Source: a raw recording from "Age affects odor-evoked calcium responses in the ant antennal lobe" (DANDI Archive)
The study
The authors image odour-evoked calcium in the antennal lobe of living clonal raider ants (Ooceraea biroi, clonal line B) and ask whether odour coding differs between young, nurse-like ants (about two weeks old) and older, forager-like ants (about two months old). Ants received one of five general odorants, two alarm pheromones or paraffin oil solvent; odours were at 3% or 48%.

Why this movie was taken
It is one recording of that collection, from a 16-day-old worker given 48% ethylpyrazine, a general odorant, triggered from 2.4 to 7.4 s. GCaMP6s (ObirOrco-QF2, 15xQUAS-GCaMP6s) reports calcium in Orco-positive olfactory sensory axons in the glomeruli. Right antennal lobe, two-photon; up is lateral, right anterior, though the picture may be rotated or mirrored. Top row: mean of 4 planes 25-70 µm deep; bottom row: 85-130 µm. Left: fluorescence, contrast fixed per row. Right: dF/F against the first 3 volumes (black -25%, dark grey no change, brighter a rise). 40 volumes, 1.21 s apart, 0-47.18 s; 0.385 µm per pixel. Only 8 of 33 planes are used, so some glomeruli are missed. Planes are aligned in x and y only; depth shifts can cause flicker or bright and dark mottling, and bleaching slow dimming.

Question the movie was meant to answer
Does calcium in the antennal lobe change around the odour presentation and, if so, where, when and in which direction?

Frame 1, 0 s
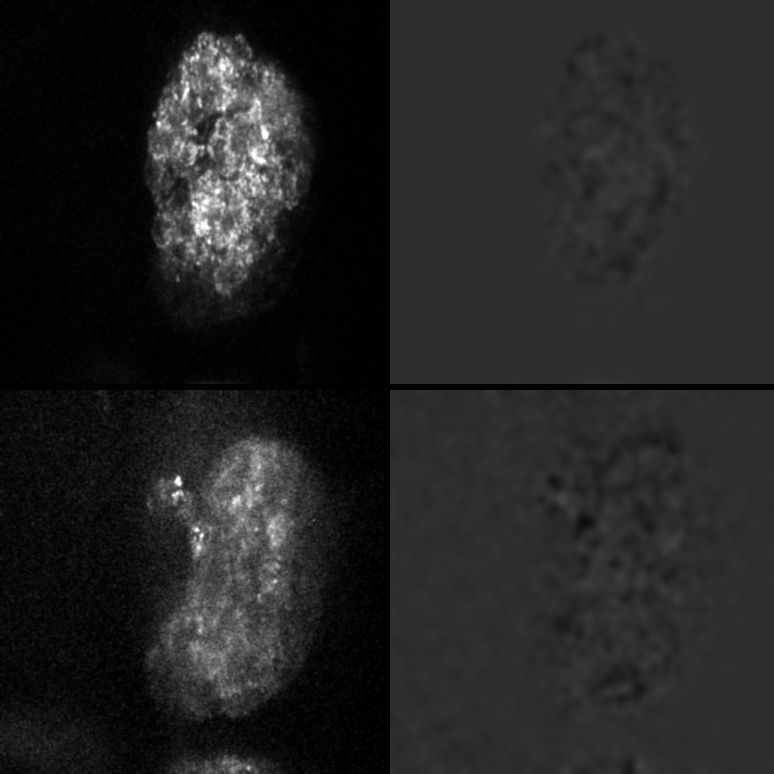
The antennal lobe is at rest, before the odour reaches the antenna. It is the ant's first olfactory relay: sensory neurons in the antenna send axons here, and in insects generally those sharing a receptor converge on the same glomerulus, where they excite projection neurons and local interneurons. Clonal raider ants have about 500 glomeruli, so an odour should be represented by which of them are driven. Because GCaMP6s sits in the Orco-positive axons, this movie reports the sensory input, not the output of projection neurons. When odorant opens receptor-Orco channels, spikes should travel to the axon terminals and let calcium in through voltage-gated channels, brightening the glomeruli concerned.

Resting GCaMP6s fluorescence already outlines the packed axon terminals in the shallow planes, with darker gaps that are probably glomerular borders or unlabelled tissue. The deeper lobe is dimmer, probably because of light scattering, with a few bright spots along one edge that may be axon bundles or small terminal clusters. Calcium is near baseline at both depths: dF/F shows only faint mottling, as expected since this volume helps define the baseline. The test is whether strong ethylpyrazine drives a few glomeruli, many, or none, and whether any calcium falls.

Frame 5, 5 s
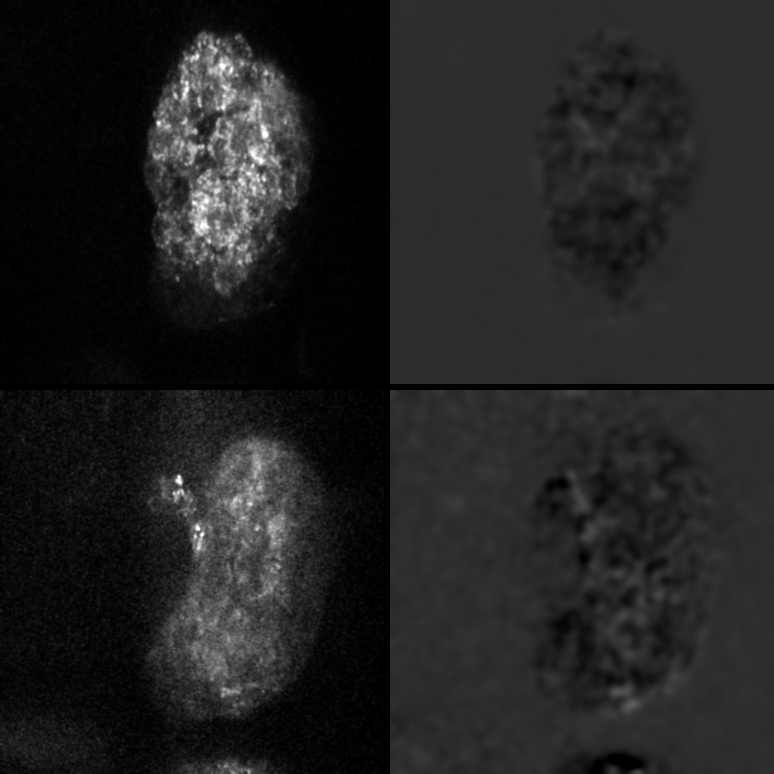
Ethylpyrazine delivery was triggered about 2.4 s before this volume, yet the sensory axons show no strong calcium rise in the sampled glomeruli. In the shallow lobe, GCaMP6s fluorescence keeps its resting pattern and drifts about 6% below baseline over most of the neuropil, without a compact bright glomerulus.

The deep lobe also dims patchily, by a similar amount. Its one candidate for excitation is a small brighter patch at the presumed medial margin, where a short streak of axon terminals now stands out by about 10%. A few receptor types responding there would look like this, since their axons converge on small targets. However, the neighbouring separate tissue darkens by about a quarter in the same step, light and dark bands pair up along the axon clusters on the posterior flank, and fine structure across the deep planes changes abruptly from the volume before. A depth shift is therefore the likelier cause. The broad dimming could reflect less calcium entry, through reduced receptor firing or presynaptic inhibition, but tissue movement explains it too. A real response should grow in place while the structures around it stay the same.

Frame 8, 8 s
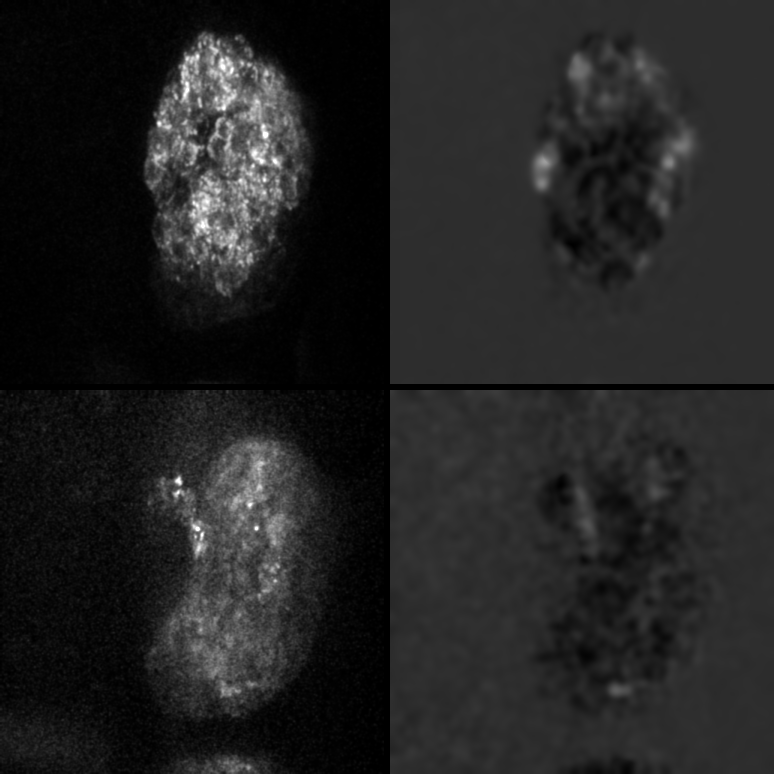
Sensory axons in a few glomeruli are now probably responding to ethylpyrazine. In the shallow lobe, calcium rises from about 6 s at the presumed posterior margin and along the anterior margin, and strengthens in place through 8 s, when the posterior site has more than doubled; weaker spots of about 30% emerge toward the lateral end. The posterior signal belongs to an oval glomerulus already faintly visible at rest, whose rim and interior brighten together. Such compact, growing signals fit a few receptor types driving their own glomeruli. The roughly 3 s lag after the trigger probably includes odour travel to the antenna.

Fine outlines shift at 6 s, but they are stable over the next two volumes while these sites keep brightening, so movement alone does not explain the rises. The central neuropil sits about 10% below baseline. In flies, local interneurons inhibit the axon terminals presynaptically (PMC4994068), but this dimming began before the rises, so displacement or bleaching would explain it as well.

Deep axons show no comparable rise yet. The medial candidate narrows to a spot that stays only weakly raised, a thin stripe appears beside the posterior axon cluster, probably from the shift at 5 s, and a streak of terminals near the lateral end is just beginning to brighten.

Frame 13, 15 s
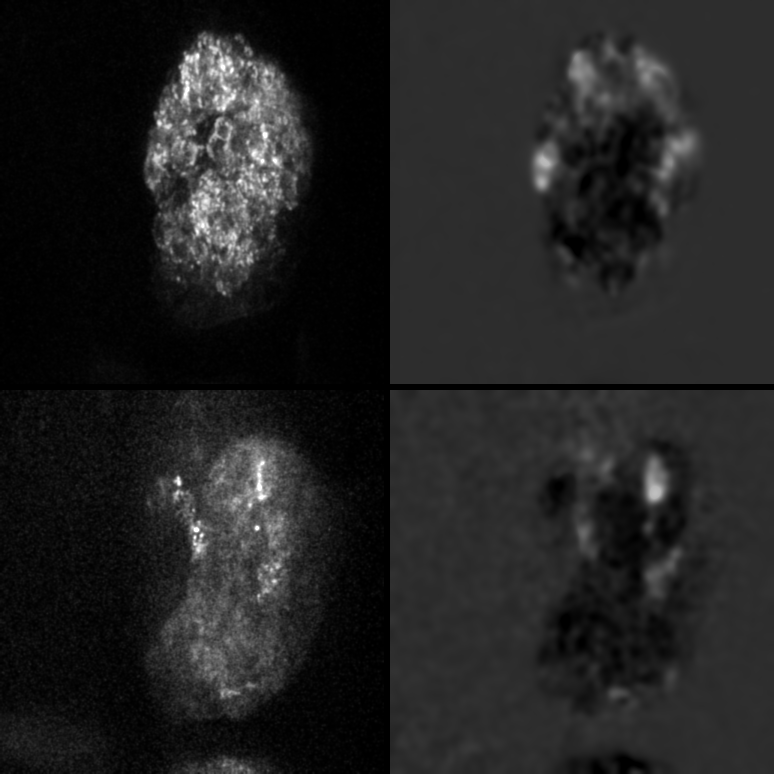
The calcium response keeps spreading after the odour trigger ends, and now includes deep axons. A compact streak of terminals near the lateral end of the deep lobe, visible only as a faint line before, lights up in place, reaching nearly +40% by 10 s and about +60% by 12 s, and then holds. The bright point and terminal cluster beside it keep their shapes meanwhile, so its axons probably gained calcium rather than moved into view. A much weaker patch farther down the anterior side follows from 10-12 s. In the shallow lobe, the posterior-margin glomerulus peaks at about three times baseline at 12-13 s and the lateral spots strengthen, while the lower part of the anterior band stays weak.

Fixed positions and different time courses fit several glomeruli driven by receptors of different sensitivity. Growth for about 5 s after the trigger cannot come from GCaMP6s decay alone; lingering odorant or prolonged firing could cause it. In flies, strong odours prolong receptor neuron firing, and calcium in the axon terminals outlasts their electrical response (PMC4994068). Some depth displacement is probably mixed in, since the surrounding deep neuropil and the separate medial tissue darken.

The shallow centre lightens at 10-11 s, then darkens again, so its dimming is not a steady inhibition that simply follows the odour.

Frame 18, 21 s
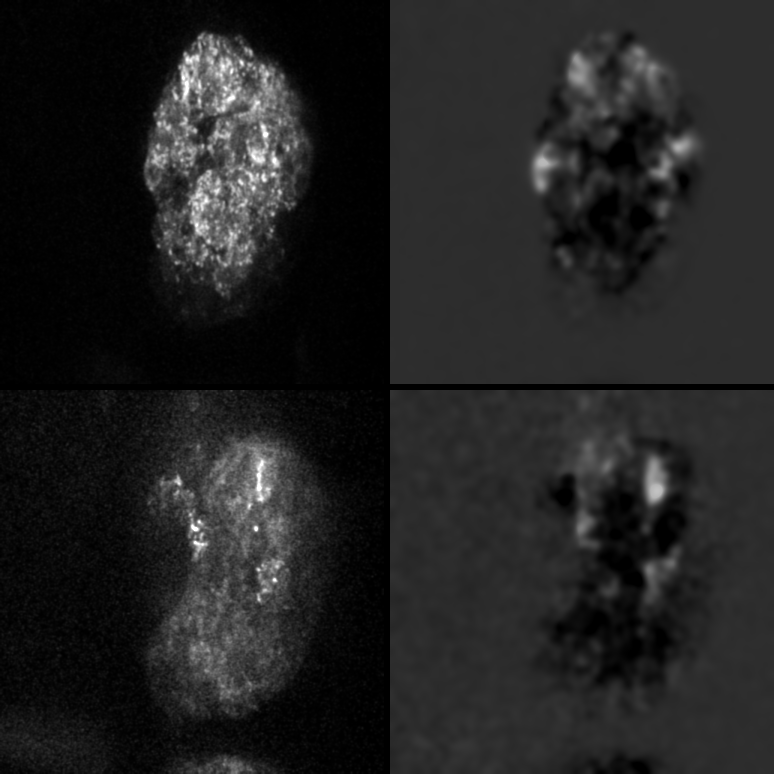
The sensory axons hold their raised calcium without spreading further: the deep lateral streak, the weak anterior patch below it and the shallow margin spots stay up in the same places, about 13 s after the odour trigger ended. The streak creeps up to about +75%, while the posterior-margin glomerulus has slipped slightly from its peak. GCaMP6s typically decays within a few seconds, so the plateau needs calcium that stays high in the terminals, from lingering ethylpyrazine, receptors that keep firing or slow calcium clearance.

The tissue is also displaced in depth. In the shallow lobe, the ring-like outline near the central gap disappears by about 16 s, while another becomes clear closer to the anterior side, so different tissue is being sampled. The posterior glomerulus and the deep streak do not jump when this happens, so their rises do not simply follow the displacement. In the deep lobe, by contrast, the spot at the medial margin fades by about 17-18 s, leaving little support for it as a glomerular response.

The central dimming breaks into lighter and darker patches, as shifting borders would produce, so it is weak evidence for inhibition. The compact rises remain probable odour responses, with displacement altering the pattern around them.

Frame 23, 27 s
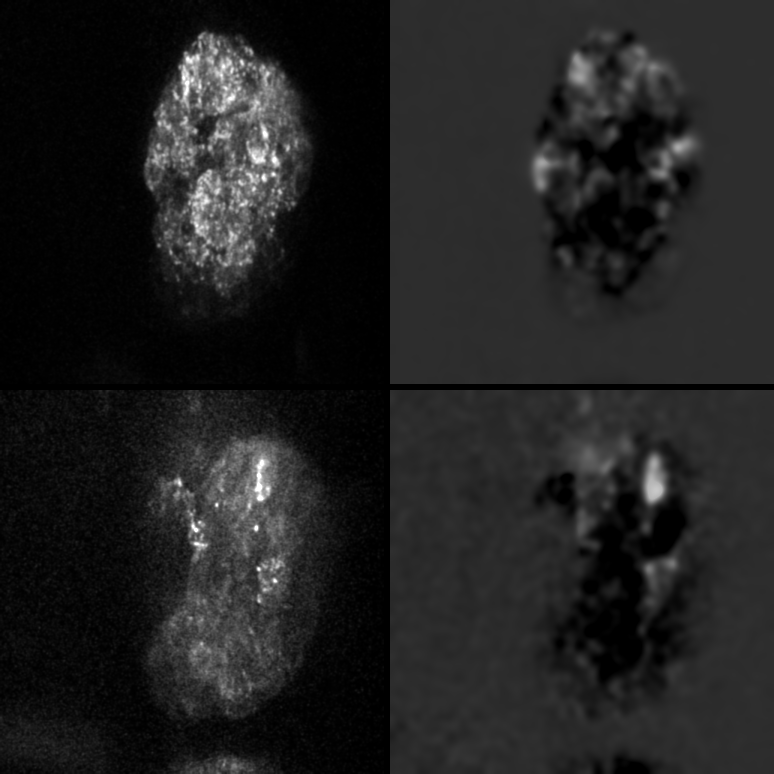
About 20 s after the odour trigger ended, the sensory axons show no new calcium rise, and only the shallow responses begin to decline. The posterior-margin glomerulus slips from about +185% to about +155%, and the lateral spot nearer the anterior side weakens slightly, while the deep lateral streak stays at its fullest brightness, near +80%. Recovery this slow suggests that the receptors are still being driven, for example by ethylpyrazine retained in the antenna, or that calcium leaves the terminals slowly.

Displacement continues around these sites. Within the deep streak, the axon terminals now look more beaded, and fine bright points appear nearby that were not evident at 21 s. The dark patch just medial to the streak deepens to about a third below baseline as a soft cluster of terminals fades from view, which is better explained by terminals leaving the sampled planes than by inhibition.

The deep central neuropil also darkens further and more continuously. Inhibition of the axon terminals would be expected to relax after the odour, so this late deepening more probably reflects continued drift, perhaps with some bleaching.

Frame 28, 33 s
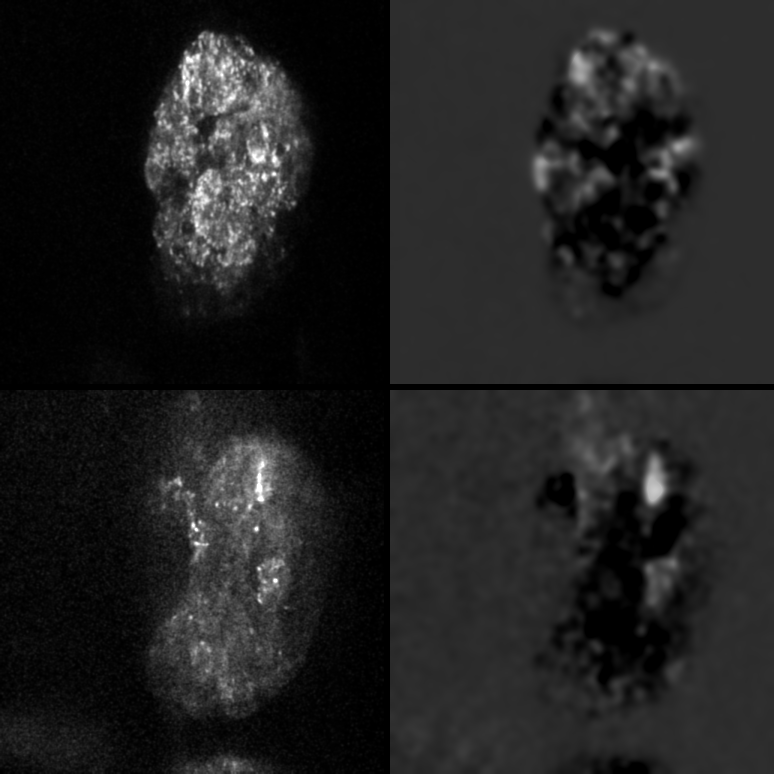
The sensory axons change little 20 to 25 s after the odour trigger ended: no sampled glomerulus shows a new response, and calcium falls only slowly. The anterior-margin site of the shallow lobe eases from about +95% to about +85%, while the posterior-margin glomerulus and the lateral spots hold. The deep lateral streak keeps its brightness and place, near +80%, as do the dark patch beside it and the dimmed central neuropil.

The one gradual change is in the deep anterior patch, where the signal spreads from a band at its lateral edge into the body of a cluster of axon terminals. More calcium entry could do this, but so late after the odour, terminals moving slowly into the sampled planes seem likelier.

The slow easing at one site beside steady signal at others suggests that calcium is cleared, or firing fades, at different rates in different glomeruli. Slow drift could also contribute, and it remains the better explanation of the lasting falls. Prolonged firing in the deep streak's axons, perhaps from retained ethylpyrazine, fits their plateau.

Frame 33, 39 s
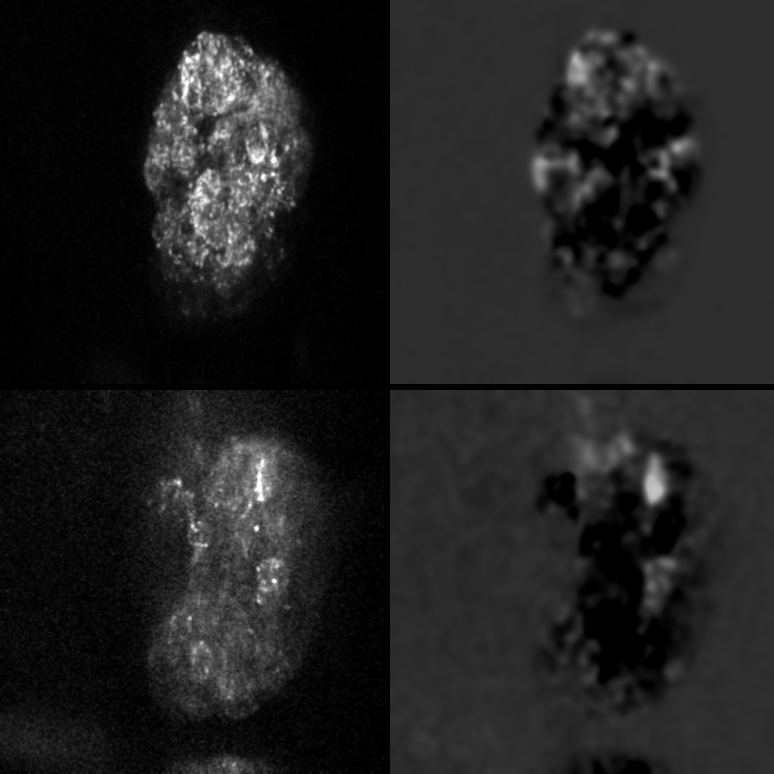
The sensory axons show no new calcium response 26 to 32 s after the odour trigger ended. In the shallow lobe, the anterior-margin site and the lateral spot nearest it lose a little more of their rise, while the posterior-margin glomerulus keeps most of its own. The deep lateral streak and the patch of terminals farther down the anterior side keep their place and brightness.

The main change is a further fall in the deep lobe: from about 34-35 s, the dimmed central neuropil extends to the posterior flank, where the beaded axon cluster loses brightness and stays dimmer. Reduced calcium entry could do this, but odour-linked inhibition starting so late is unlikely. At the same time, a ring-like outline, probably a glomerular border, becomes clearer in the medial part of the deep lobe. Structure sharpening in one place while axons fade in another fits continued slow drift in depth.

The streak's steadiness during this drift is compatible with lasting calcium in its axons, but firing sustained this long without any decline would be unusual, so some of its later brightness may come from displacement.

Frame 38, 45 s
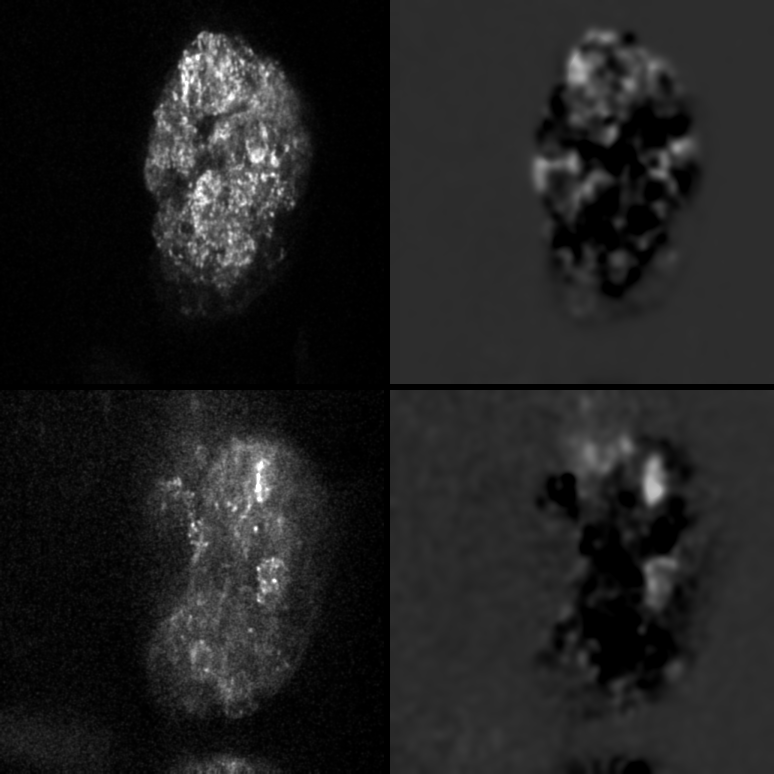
Calcium in the shallow glomeruli continues its slow decline 32 to 38 s after the odour trigger ended, with no new response. The posterior-margin glomerulus drops to about +135%, two-thirds of its peak rise, and the anterior-margin site and the lateral spot nearest it weaken as well; part of this follows a lobe-wide dimming that may be bleaching. The posterior-side lateral spot holds. The deep lateral streak is still strongly raised; its slight fading at the end is no larger than its fluctuations between volumes. The anterior terminal patch is, if anything, a little stronger, and the dark central regions remain at both depths.

GCaMP6s lag cannot hold a signal this long, so the terminals themselves would have to keep a high calcium level, through retained ethylpyrazine, continued firing or slow clearance. The medial ring-like outline noted at 39 s is now less distinct, consistent with small continuing tissue movement.

A rise followed by slow partial decline at the shallow margins fits a strong, prolonged odour response. The falls, and the late growth of the anterior patch, are better explained by displacement.

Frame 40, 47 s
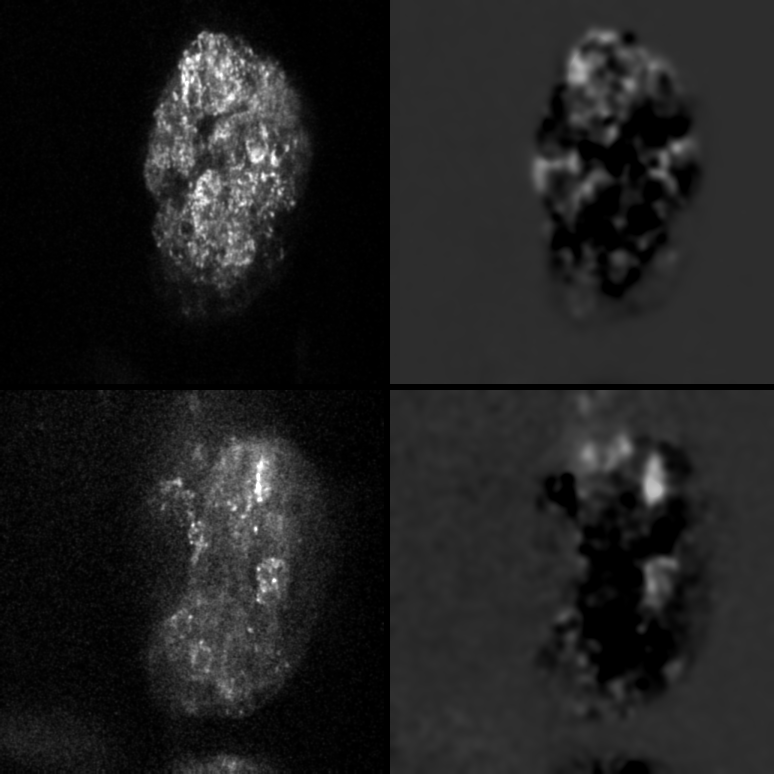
The sensory axons end the recording only partly recovered, almost 40 s after the odour trigger ended. The posterior-margin and anterior-margin sites of the shallow lobe are down to about 60% of their peak rise, whereas the posterior-side lateral spot, the deep lateral streak and the anterior terminal patch stay up, and both central dark regions persist. At the lateral tip of the deep lobe, posterior to the streak, two weakly raised spots look more distinct as the diffuse glow around them fades. Since the nearby tissue outlines also change slightly, this is more likely a small depth shift than new calcium entry.

Over the whole movie, signal rose at the shallow margins from about 6 s and in the deep streak from 8 to 12 s, in structures that were already visible and kept their places. These are probably odour-driven calcium rises that outlast the odour. The central falls and the slow growth of the anterior patch accompany changing outlines, so they are not good evidence for inhibition or excitation. A solvent trial in the same ant, with depth correction, would help separate these readings.

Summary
In the antennal lobe, Orco-positive axons carry input from the antenna into glomeruli. Odour-driven spikes should let calcium into their terminals and raise GCaMP6s fluorescence there. At 0 s the lobe was near baseline. At 5 s, after the 2.4 s trigger, both depths had dimmed slightly and the deep tissue shifted. From about 6 s, signal rose at the presumed posterior margin and along the anterior margin of the shallow lobe, then at lateral spots; the posterior glomerulus reached about three times baseline at 12-13 s. In the deep lobe, a compact lateral streak of terminals began to brighten at 8 s and gained about 60% by 12 s, after the trigger ended at 7.4 s. The posterior and anterior sites then declined slowly, to about 60% of their peak rise by 47 s, while the streak stayed near +75%. Central neuropil stayed dim or darkened at both depths.

The posterior glomerulus and the streak were faintly visible beforehand and brightened in place while nearby structure held, so calcium probably rose there. Glomerular outlines changed at 5-6 s, at about 16 s and slowly afterwards, so displacement, with some bleaching, probably explains the falls and the slow growth of the deep anterior patch.

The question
Yes for rises, less clearly for falls. Calcium probably rises after odour onset, first at the shallow margins (8 s), then in the deep lateral streak (15 s), and it outlasts the odour. In a second ethylpyrazine trial of the same ant, the same shallow sites and the same streak rise at nearly the same times, whereas an ethanol trial of this ant gives a different pattern that recovers by about 33 s. This favours an odour-linked response over chance drift, though drift was similar in both ethylpyrazine trials, and two other ants given this odour did not show the same map. There is no solvent trial here. The falls began by 5 s, deepened long after the odour and accompanied changing outlines, so they are not good evidence for inhibition. Unsampled planes could also hold a response that was missed.

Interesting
1. The deep lateral streak stays raised for more than 35 s. Its axons might fire persistently because ethylpyrazine clears slowly from the antenna, or calcium may leave the terminals slowly; in flies, strong odours give terminal calcium that outlasts the electrical response (PMC4994068). Drift may add to the plateau. Confidence is moderate that the onset is a real calcium rise, low in the cause of its persistence. Solvent and dose trials, full-depth registration and a calcium-insensitive second fluorophore would separate these.

2. Several outlines are ring-like, brighter at the rim than inside, including the responding posterior glomerulus (8-21 s) and a deep medial ring (39 s). Sensory terminals may concentrate in the outer part of glomeruli, as labelled axons do in honeybees (PMC4148592). Confidence is moderate that rings exist, low that they show this arrangement. Immunostaining sensory axons together with a synaptic marker and filled projection neurons would test it.

3. Apparent tissue displacement begins within a few seconds of the trigger. The ant may have moved its antennae, mouthparts or gut in response to the odour, though air flow or spontaneous movement could coincide. Confidence is low. Filming the ant during odour, solvent and no-trigger trials would test this.

